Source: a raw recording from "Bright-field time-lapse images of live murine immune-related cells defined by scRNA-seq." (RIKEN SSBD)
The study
Single live mouse cells were filmed in bright field, then isolated by an automated cell picker and profiled by single-cell RNA sequencing, which gave each cell its type. One set covers three cell lines (T cell, leukemia, hematopoietic progenitor); the other covers primary blood CD4+ T, CD8+ T and B cells.

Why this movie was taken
It is one of many recordings pairing a live cell's appearance with its sequenced type, and was not chosen for any event. It shows one cell assigned to the T cell line; the lines were apparently imaged as a mixture (inferred from the file name). Greyscale transmitted light, Nikon Ti2-E, 20x objective, one focal plane; there is no fluorescent marker, and brightness is optical contrast that depends on focus. No treatment or control is recorded; medium, temperature and substrate are unknown. 30 frames, 1 min apart, 0 to 29 min. The field is a 32 x 32 µm crop, enlarged 4x to 0.08 µm per pixel, with fixed contrast and no frames dropped or averaged. The crop appears to be re-centred on the cell in each frame (inferred), so travel across the dish cannot be read.

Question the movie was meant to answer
What do the shape, outline, size and internal texture of this cell look like over 29 min, and do they change?

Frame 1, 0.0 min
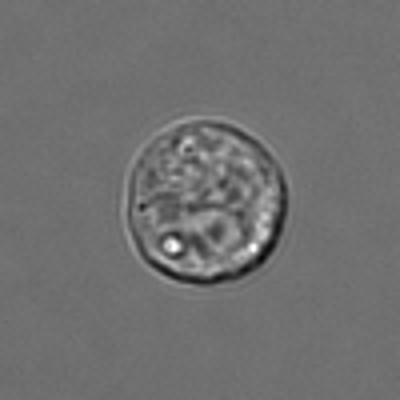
This is a single mouse cell, assigned by its transcriptome to a T cell line. Lymphoid lines like this usually grow in suspension: a contractile actin cortex under the membrane, together with membrane tension, pulls the unattached cell into a sphere. A large nucleus normally fills most of the cell, squeezing mitochondria, vesicles and lipid droplets into a narrow cytoplasm. When such cells polarise, the cortex breaks symmetry and pushes out a leading edge and a trailing uropod. With no stimulus recorded, the movie asks how far the cell's shape and contents vary on their own over half an hour, as a visible counterpart to its expressed genes.

At the start the cell is rounded and unpolarised, with an intact, nearly smooth edge and no blebs, lamellipodium or uropod. At about 12.5 µm across it is larger than a resting blood T cell (typically 6–7 µm), as expected of a growing line. The interior is densely granular, so organelles probably lie above and around the nucleus, whose border I cannot trace with confidence. A smoother area in one half, with a darker centre, could be part of the nucleus with a nucleolus, or a vacuole. The highly refractile body beside it, roughly 1.5 µm wide, is probably a lipid droplet or dense vesicle.

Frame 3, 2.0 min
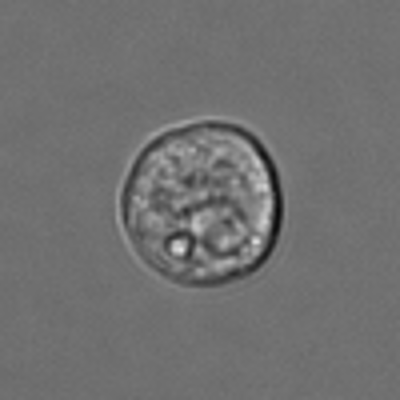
The cell keeps its size but is not mechanically still: its cortex and contents rearrange within a minute. At 1 min the edge nearest the refractile body looks doubled, with a faint outer border beyond a darker inner line. By 2 min this gap has largely closed and the cell is slightly less circular. A shallow bleb would explain it: membrane lifts off the actin cortex, cytoplasm fills the space, then new cortex forms and myosin pulls it back. One frame cannot exclude a tilt or focus change.

The refractile body shifts about 1 µm inward and then back, so it is not fixed in place; flow of cytoplasm or rocking of the whole cell is likelier than sustained motor transport. Small granules rearrange too much to follow at this interval.

The smoother area now shows a rounded border about 4 µm across, which favours a discrete compartment such as a vacuole. It looks small for the whole nucleus, though a nuclear lobe remains possible.

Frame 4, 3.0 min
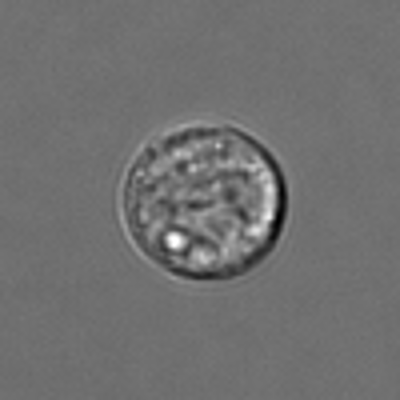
The cell stays rounded and unpolarised while its cortex and contents keep rearranging. Its outline changes from slightly elongated along one axis to slightly wider along the other, with no clear change in size, as expected if uneven cortical tension reshapes a cell of near-constant volume. Along the margin opposite the refractile body, a broken dark line now lies beneath a fainter rim and meets the sharper neighbouring edge at a slight corner. This could be another shallow membrane lift or local cortical contraction, but tilt would look similar, and no bleb clearly projects.

The refractile body moves only about 0.5 µm but looks brighter, so it has probably changed height relative to the focal plane. The rounded 4 µm compartment can no longer be traced, and streaky texture fills its place. That weakens my vacuole reading: the cell or its contents may have rolled it out of focus, or its border may have been a chance alignment of organelles. Little in-plane movement of the refractile body argues against simple rotation within the image plane.

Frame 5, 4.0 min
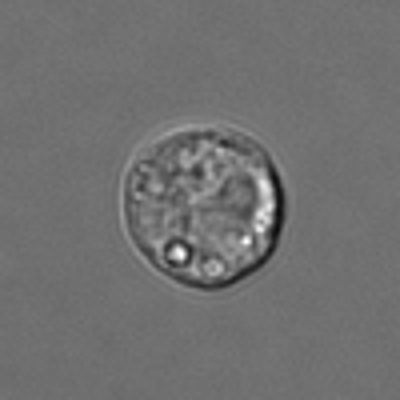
The cell's contents and edge shift together over this minute, without polarisation or clear growth. The refractile body and a paler neighbour both move about 1 µm outward, while the nearest margin bulges by roughly 0.5–0.7 µm, so they keep a similar distance from the membrane. That fits local cortical relaxation with cytoplasm flowing in, or the whole cell rolling, better than separate motor transport; re-centring could add some of the apparent shift. The margin beside the bulge is flatter, and the faint-rimmed stretch now extends farther around the opposite edge. A spreading change in cortical tension could do this, but so could tilt.

The refractile body now has a sharp dark ring and the neighbour resolves as a ring, so both are discrete droplets or vesicles, probably nearer focus. A smoother region, about 5 µm across, reappears beside a bright band that holds several granules. It could be part of the nucleus, more than the vacuole I first favoured, but no complete envelope is visible. The band lies just inside the thick dark edge, on the side it has kept since the start, so much of its brightness is probably edge optics and it is weak evidence that a nucleus pushes organelles aside.

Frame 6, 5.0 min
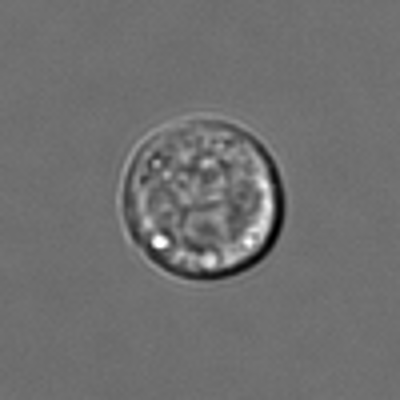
The cell rounds up again: the bulge seen at 4 min is gone, the flattened stretch beside it is convex, and the diameter stays near 13 µm. A relaxed patch of cortex regaining tension, probably through actin rebuilding and myosin contraction, would restore the sphere without a volume change. The dark edge is also broader and more even, so a change in focus or tilt may contribute to the smoother look.

The contents do not follow as one unit. The refractile body slides about 1.4 µm along the margin relative to the cell, while its paler neighbour moves under 0.5 µm, widening their separation from about 3 to 4 µm. This weakens my suggestion that they shift together and rules out simple in-plane rotation; local flow, independent transport or out-of-plane rolling remain possible. The refractile body now abuts a slight notch in the edge, and its weaker dark ring suggests a height change.

The smooth region breaks into smaller outlined patches, so the nucleus remains unresolved.

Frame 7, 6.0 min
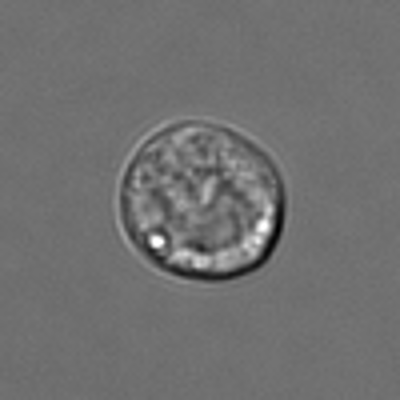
The cell loses its brief roundness: the margin opposite the refractile body, smoothly convex a minute ago, is now flattened over several micrometres and meets its neighbours at blunt shoulders. Width stays near 13 µm and no protrusion forms, so uneven cortical tension reshaping a cell of similar volume remains the simplest explanation. The dark edge also thins along the flattened stretch, so tilt may contribute.

The refractile body barely moves (about 0.2 µm), while its paler neighbour blurs into surrounding granules. Its slide at 5 min was therefore a step, not steady travel, which suits intermittent flow or rocking better than sustained transport. The notch beside it has smoothed out.

A rounded, finely textured region about 5 µm across reappears, partly bounded by a dark arc. It could again be part of the nucleus, or a lobe, though its inner border remains unclear. Discrete granules lie in the bright crescent between it and the membrane, but the crescent still follows the thick dark edge, so edge optics probably make it look more crowded than it is.

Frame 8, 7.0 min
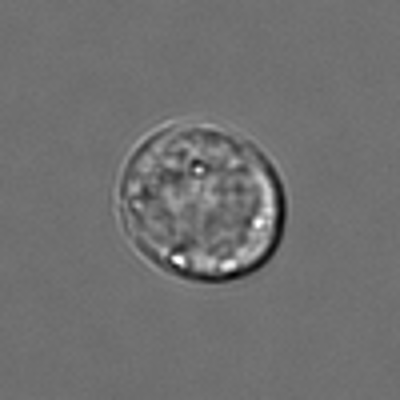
The cell's contents swing back around the periphery as its edge rounds out again, with width still near 13 µm and no polarity. The refractile body moves about 2.1 µm (25°) along the margin after its pause at 6 min, in the opposite direction to its slide at 5 min, so it returns nearly to its 4 min bearing. If a pale body ahead of it is the earlier neighbour, it turns through a similar angle and keeps a spacing near 3.9 µm. A bright granule farther along moves the same way, but only by about 5°. Two bodies keeping step suggests that a large part of the contents, or the whole cell, turned, with rolling or cytoplasmic shear explaining the smaller angle. The reversal suits rocking better than sustained motor transport, although one-minute sampling could hide a short motor run.

A ringed body, probably a small vesicle or droplet, appears well inside the margin where none was distinct before. It more likely came into focus than formed. Meanwhile the flattened margin becomes convex, and a faint outer rim separates from an inner dark line, ending at a small step. Out-of-plane rolling would explain both, though a shallow membrane lift could also make the step.

The 5 µm outline is lost, and the bright crescent borders a broad, finer-textured centre. The nucleus may be larger than that patch suggested, but nothing traces its boundary.

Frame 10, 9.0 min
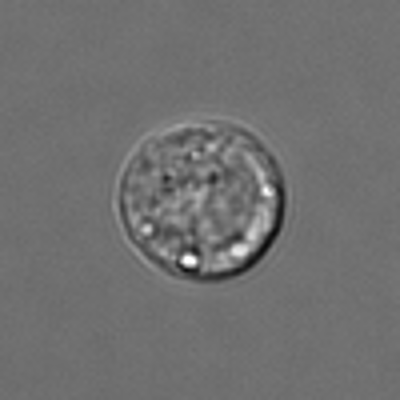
The cell's peripheral contents now circulate together in one direction, the direction of the step at 7 min, while the cell stays round and about 13 µm across. If the four brightest peripheral bodies keep their identities, all of them, on three sides of the cell, shift the same way around the margin in both minutes: the refractile body about 0.8 µm, the others roughly 1.4–2.6 µm. A shared direction on several sides points to the whole cell turning. The angles differ, however, from about 10° to 30°, so the turn is not purely rigid and in-plane; tilt or cytoplasmic shear probably adds to it. Separate motor runs would hardly agree in direction.

The step in the rim seen at 7 min is gone by 8 min; a blunt shoulder then appears along the bright crescent's side and largely rounds off by 9 min. Cortical tension or rolling could do either. The small ringed body fades, probably leaving focus. The bright crescent keeps its place under the thick dark edge while granules move through it, so it is largely edge optics and says little about where the nucleus lies. No envelope can be traced.

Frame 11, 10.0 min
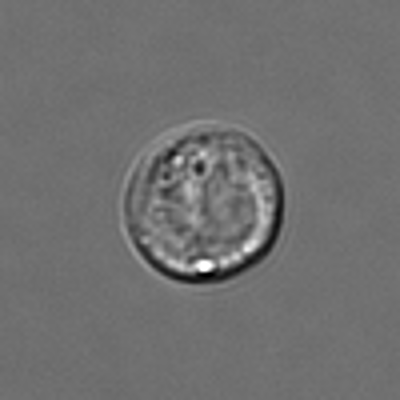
The cell keeps turning in the same sense, and an organelle-poor crescent now opens beneath its edge on the side opposite the bright band. The refractile body travels about 1.3 µm along the margin. Where bodies can be matched, the others shift the same way, by about 5° to over 30°, most in the interior near the new crescent. The third minute of shared direction strengthens whole-cell turning, with out-of-plane rolling or internal shear explaining the unequal angles.

The crescent is smooth, up to about 2 µm wide, between a faint outer rim and a broken dark line bordering the granules. Cell width stays near 13 µm, so granules have withdrawn from the membrane there rather than the edge pushing out. A broad, shallow bleb or thickened cortical actin could exclude organelles, but rolling could produce the same view, especially as the opposite dark edge thickens.

A 1 µm dark-centred ringed body sharpens nearby, probably a vesicle changing height. The cell has not clearly polarised.

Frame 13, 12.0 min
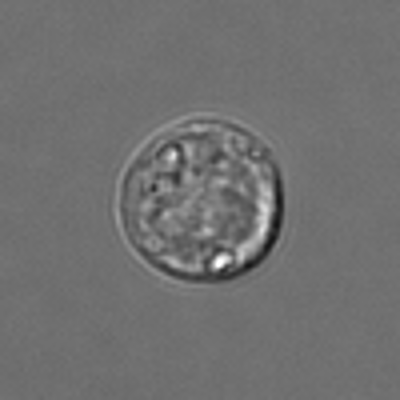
The cell keeps turning in the same direction, but more slowly, and its cytoplasm partly refills the organelle-poor crescent. The refractile body travels about 1.2 µm along the margin in the first minute and no more than about 0.4 µm in the second. Where granules can be matched on other sides of the cell, they also advance the same way, by roughly 8–20° in the second minute against about 5° or less for the refractile body. This supports whole-cell turning with internal shear or rolling rather than rigid rotation.

The crescent still has its faint outer rim at 11 min, while small granules already appear along one flank. By 12 min an elongated bright body lies beneath the membrane in part of it, and the edge there sharpens to a single dark line. A shallow bleb retracting would fit, as would rolling; lasting cortical thickening now seems less likely. A narrower clear band, just over 1 µm wide, remains on the flank.

The outline becomes rounder at about 13 µm, with no polarity. The smooth region beside the bright crescent loses definition, so the nucleus remains unresolved.

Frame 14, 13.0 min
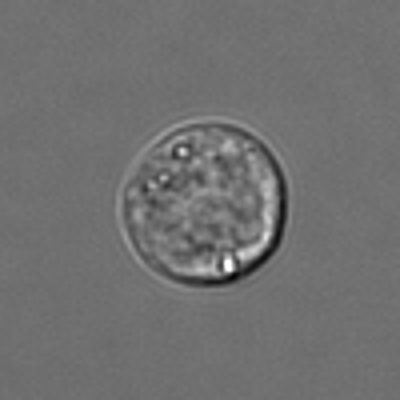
The cell's turning slows and is no longer clearly shared by all its contents, while its cortex loses some of its roundness at a steady width of about 13 µm. The refractile body advances only about 0.4 µm along the margin. A small body on the adjoining side appears to move the same way, by roughly 10°. On the far side, however, the large bright body is replaced by a compact ringed one, about 1 µm across. If they are the same vesicle or droplet, it moved about 0.9 µm against the turn; alternatively, another came into focus. Rolling or local cytoplasmic flow therefore fits better than continued in-plane rotation.

The margin flattens beside the refractile body and across the cell near the ringed body, probably through uneven cortical tension, though tilt could contribute. Granules now lie closer to the membrane in the former clear flank, further weakening lasting cortical thickening. The bright crescent is smoother and still follows the dark edge, as edge optics would; the nucleus remains unresolved.

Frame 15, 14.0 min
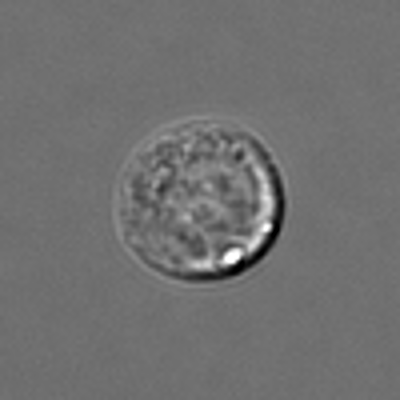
The cell rounds up again as its contents change height and place, a combination best explained by out-of-plane rolling or cytoplasmic flow. The refractile body moves about 0.8 µm along the margin and becomes broader and brighter. If the two small granules on the far side are the same pair, they shift about 0.5 µm in the opposite angular sense, so rigid in-plane rotation does not account for this minute. The compact ringed body disappears, probably by leaving focus, and a tiny bright body sharpens beside the membrane near the refractile one.

The flattened margins become convex at about 13 µm, consistent with cortical tension evening out. On the ringed body's former side, a granule-poor band roughly 1 µm wide reappears beneath a faint rim while the opposite dark edge thickens. Rolling or a focus shift would produce both, so this does not revive cortical thickening. A dark line now borders the bright crescent inwardly; it could be part of the nuclear boundary, or edge optics.

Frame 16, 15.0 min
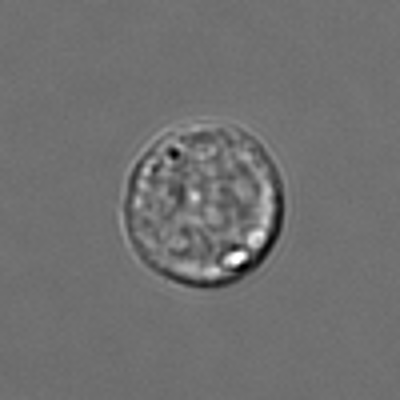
The cell's contents change height more than they circulate this minute, which fits out-of-plane rolling or a focus shift better than in-plane turning. Relative to the cell, the refractile body moves only about 0.4 µm, although it looks more elongated. Beside it, a pale ringed body about 1.2 µm across, probably a vesicle or droplet, replaces the tiny bright one. It could be the same body about 1 µm farther inward and at a different height. Across the cell, a compact dark body sharpens near the membrane. The dark spot seen at 14 min lay about 5 µm away, so this is more likely a different organelle at another height.

The granule-poor band closes, and granules now lie against a dark edge there, while the opposite edge thins. This paired change again argues against lasting cortical thickening, though a retracting shallow bleb could contribute. The cell stays round, about 13 µm wide and unpolarised. The bright crescent dims and its inner line breaks up, weakening my reading of that line as a nuclear boundary.

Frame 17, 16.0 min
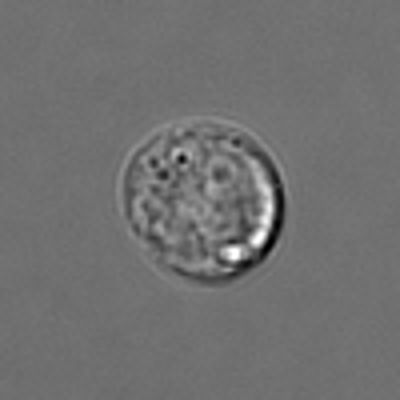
The cell probably rolls out of the image plane this minute, with one side of its contents moving inward as a unit. Two small dark organelles across from the refractile body, if they are the same pair as at 15 min, both shift about 0.9 µm inward relative to the cell and keep their spacing. A third dark body sharpens between them and the membrane, as if carried into focus behind them. The refractile body moves only about 0.3 µm, as expected if it sits near the cell's equator, where rolling mainly changes height. Local cytoplasmic flow could also move the pair.

A ring about 2.3 µm across with a dark centre appears in the interior. It could be a vacuole or a nucleolus; the nucleus remains unresolved. The bright crescent intensifies into a smooth band following the darkened edge, as edge optics would.

The cell stays unpolarised at about 13 µm, but the margin beside the refractile body's side flattens and its dark line breaks, from uneven cortical tension or tilt.

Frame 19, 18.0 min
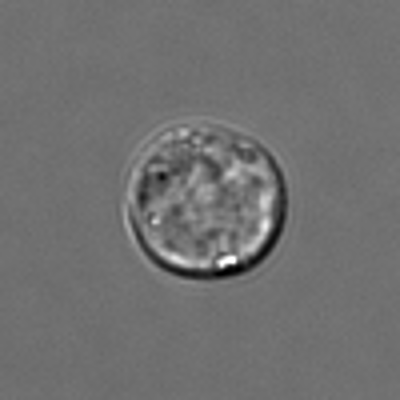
After a near-pause, the cell turns back: in the second minute its contents move against the direction held from 7 to 15 min. The refractile body shifts only about 0.5 µm outward at first, then slides back about 1 µm (roughly 10°) along the margin. A small bright body that appeared at 17 min swings about 17–20° in the same backward sense. If one dark organelle keeps its identity, it turns by a similar angle and stays at nearly constant spacing from that bright body, as in a cell carrying its contents round; the dark organelles look too alike for certainty. The refractile body turns less, so tilt or cytoplasmic shear probably contributes. A reversal suits rocking of a loosely held cell, or a change in flow, better than a steady one-way drive.

The cortex stays flattened beside the refractile body's side until 17 min, then rounds out while a slight flattening appears across the cell. Uneven tension could do this at the steady width of about 13 µm. The thick dark edge and its bright inner band spread along the newly convex margin, again favouring edge optics and tilt. The 2.3 µm ring is lost by 17 min, so it remains unidentified, and no nuclear envelope is traceable.

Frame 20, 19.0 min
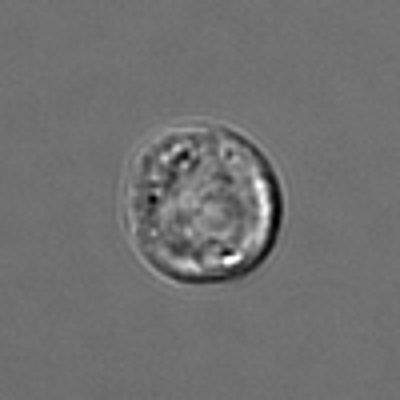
The cell reverses again: its contents turn against the previous minute's motion and back into the direction held from 7 to 15 min. The refractile body moves about 0.6 µm along the margin (about 7°), and the small bright body follows by about 10°. A dark-centred body on the far side advances about 15° if it is the same one. The dark organelle near the bright body may have moved about 25°, but a neighbour moving inward would look similar. Shared direction on several sides again fits whole-cell turning, and the unequal angles fit rolling or cytoplasmic shear; the sharpening dark and bright organelles across from the refractile body suggest that side changed height. Swinging both ways within two minutes makes rocking more likely than a sustained spin.

The cortex flattens beside the refractile body, leaving a blunt shoulder, and also across the cell, while width stays near 13 µm. Uneven tension could cause this, with tilt shifting the thick dark edge. A rounded, fine-textured region about 5 µm across reappears near the centre, possibly part of the nucleus, but without a complete envelope.

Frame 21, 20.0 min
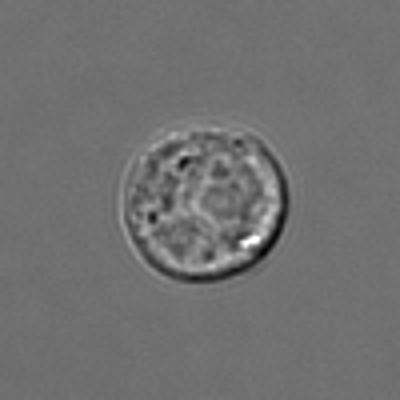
The cell turns faster in the direction of the previous minute, a second minute of coordinated motion since its reversal at 18 min. The refractile body travels about 2.1 µm along the margin (roughly 25°), and the compact dark organelle on the opposite side moves about 1.5 µm (nearly 20°). Opposite sides moving by similar angles is expected if the whole cell carries them round rather than separate motors. The turn is still not rigid: if the dark organelle farther round is the same one, it advances only about 3–5° while shifting some 0.4 µm inward, and its bright neighbours fade, so that side is probably rolling in height.

The flattened margins and blunt shoulder round out, consistent with cortical tension evening out at about 13 µm. The dark edge also thins and its bright inner band dims, so tilt or focus contributes.

The rounded, fine-textured region now has a pale curved border on its inner side, with a second patch beyond it. These could be nuclear lobes, but organelles at different heights could draw the same line.

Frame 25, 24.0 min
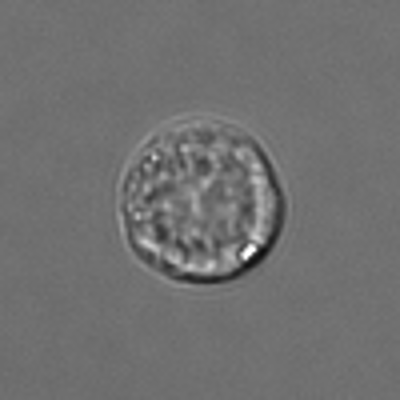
The cell's coordinated turning breaks down. By 21 min the refractile body steps back about 1.9 µm (over 20°) along the margin, undoing most of its advance at 20 min, while two dark organelles across the cell move by only a few degrees. The body alone therefore moved back, or that side rolled or its cytoplasm flowed more than the other; a rigid turn would have carried all three. It then pauses, moves forward about 0.8 µm by 23 min and pauses again. If one dark organelle across the cell keeps its identity, it shifts by roughly 15° in that forward sense between 21 and 23 min, so some shared turning returns. A free cell nudged by the medium could rock like this.

The organelles on that far side also change height: two compact dark ones fade, and small bright granules occupy nearby places by 24 min. Some may be the same bodies, their contrast inverted by focus. A faint ring about 2 µm across shows near the margin at 23 min, probably a vacuole or large vesicle passing through focus.

The cortex stays mobile at about 13 µm. A doubled rim appears along one flank at 22 min, and by 24 min a flattened margin and blunt shoulders lie elsewhere, with smooth bands under the edge. Uneven tension with shallow membrane lifting could explain this, as could tilt. The pale curved border is lost by 21 min, weakening my nuclear-lobe reading.

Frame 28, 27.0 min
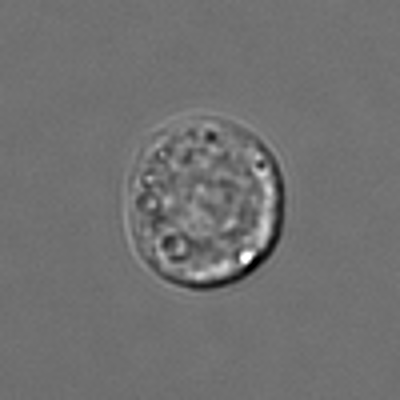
The cell's coordinated turning does not resume. The refractile body only rocks by about 0.4–0.7 µm per minute, slightly forward and then back, and becomes more compact. A row of small bright or ringed granules, probably vesicles or droplets, stays on the far side. If one dark organelle at the margin is the same at 25 and 27 min, it shifts by roughly 20–25° against the refractile body's net drift, so local flow or rolling fits better than rigid rotation.

A ring about 2.5 µm across is hinted at by 25 min, is only a partial arc at 26 min and sharpens by 27 min, close to where a faint ring showed at 23 min, so it is probably a vacuole or large vesicle changing height. The ring seen at 16 min lay on the other side of the cell, about 7 µm away, so it was more likely a different structure. The later ring's off-centre position makes a nucleolus less likely.

The margin steps inward briefly at 26 min, then smooths as the cell becomes slightly elongated, through uneven cortical tension or tilt. Curved bands at 25–26 min and peripheral organelles at 27 min surround a finer-textured centre, which is compatible with a central nucleus, but its envelope is still not traceable.

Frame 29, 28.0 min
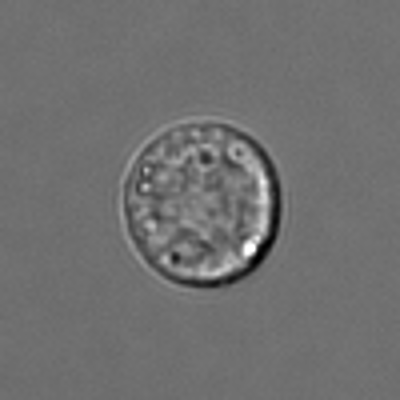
The cell's contents turn together again this minute, in the forward direction of 7–15 and 19–20 min and against the refractile body's drift at 26–27 min. The refractile body advances about 10° around the margin, and where the others can be matched they go the same way: the dark-centred body farther along its side by roughly 20°, and the granules across the cell by about 8–22°. Agreement on several sides favours whole-cell turning over separate motor transport, with rolling or cytoplasmic shear adding to the unequal angles.

The 2.5 µm ring gives way to a weaker, broader oval outline about 20° onward in that sense. It could be the same vacuole or large vesicle, carried round while leaving focus. Near its former place, a compact dark organelle has come into view. Another dark organelle across the cell appears to have moved about 1.8 µm inward, although a neighbour entering focus would look similar.

The cell loses its slight elongation, consistent with cortical tension evening out. Its previously faint margin also sharpens, so tilt or focus contributes. It remains unpolarised.

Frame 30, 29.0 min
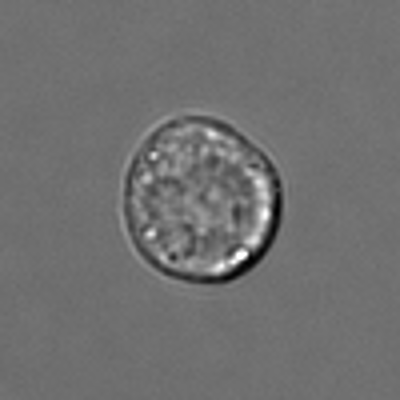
The cell reverses its turn and loses its roundness: most of its contents swing back against the previous minute's direction, but shear apart. The refractile body moves back about 13° along the margin, roughly undoing its advance at 28 min. If they are the same bodies, the dark-centred organelle across the cell moves about 10–15° and the ringed body, now a dark slit near the edge, about 20° in that backward sense. The granules opposite spread apart: two go with them by about 5–12°, while a third moves about 10° the other way. Whole-cell turning with cytoplasmic shear or rolling explains this better than rigid rotation, and the immediate reversal suits rocking better than a sustained drive.

The cortex flattens, even slightly indents, beside the ringed body, leaving blunt shoulders and a rounder bulge next to it at an unchanged width near 13 µm. Uneven tension pushing cytoplasm sideways would do this; tilt could contribute.

Over 29 min, the cell shows no clear growth, lasting polarity or division. Its outline and internal texture fluctuate by the minute, while its size and overall rounded form persist. The nucleus remains unresolved.

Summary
This unpolarised cell, assigned to a T cell line, holds a near-spherical form about 13 µm across, probably through cortical tension, while its contents keep moving. If the refractile body, probably a lipid droplet or dense vesicle, is one object throughout, it first rocks back and forth, then moves roughly 70° one way around the cell from 6 to 13 min and a little farther by 15 min. Organelles on several sides share this motion at 8–12 min, so the whole cell probably turned, with rolling or cytoplasmic shear added. After that the motion swings both ways: contents turn back at 18 min, forward at 19–20 min, forward again at 28 min and back at 29 min. At 21 min the refractile body steps back over 20° while organelles across the cell hardly move. The later movements largely cancel, so its position differs by only about 15° between 13 and 29 min. Meanwhile the margin flattens and rounds repeatedly, as uneven cortical tension or tilt would produce. The bright crescent and the thick dark edge beside it keep a nearly fixed direction while the contents turn, so they are mainly edge optics and poor evidence for crowded organelles or a nucleus.

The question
The movie answers the question partly. Overall shape and size are clear: the cell stays rounded, about 12.5–13.5 µm across depending on where the edge is drawn, without clear growth, division or lasting polarity (compare 0, 13 and 29 min). Its outline does change, from nearly smooth at 0 min to flattened at 6 and 19 min and slightly indented at 29 min, although one focal plane cannot fully separate reshaping from tilt. Internal texture stays granular, but its pattern changes by the minute; the refractile body seems to persist while rings and dark organelles come and go (16, 19, 27 min), probably often through focus. The nucleus is never resolved. One cell cannot show which features are typical of this T cell line.

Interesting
1. The cell turns intermittently, and often reverses, without polarising. Passive rotation may be enough: by the Stokes–Einstein–Debye relation (PMC6427369), a free sphere of this size in a water-like medium would turn by roughly 16–19° (r.m.s.) per minute about any one axis, and the refractile body's steps are about 12°. Contact with the dish would slow this, and medium flow or cortical flow could also contribute. I am fairly confident of coordinated turning in some minutes, but not of its cause. Fast three-dimensional imaging with surface beads, with fixed cells as passive controls and myosin inhibition, would separate whole-cell rotation from internal flow.

2. The margin flattens and recovers within minutes (6–7, 19–20 min), and a granule-poor band opens and closes at 10–15 min. Cortical tension fluctuations or shallow blebs could explain this; blebs in other cells grow in 10–30 s and retract over 1–2 min (PMC4632591), fast enough to be missed or caught once at this interval. I am moderately confident that the outline changes, but have low confidence in blebbing. Membrane and actin markers, imaged every few seconds before and after blebbistatin, would test it.

3. One refractile body seems to last 29 min, although it looks more elongated after about 17 min and one-minute gaps leave room for a swap. A ring of about 2.5 µm sharpens at 27 min, close to where a faint one showed at 23 min; the ring at 16 min lay on the other side of the cell and was probably a different structure. Lipid storage and a vacuole are possible. Persistence of the body is likely; both identities are uncertain. BODIPY, LysoTracker and a nuclear dye would identify them, and comparing many sequenced cells could link them to metabolic genes.

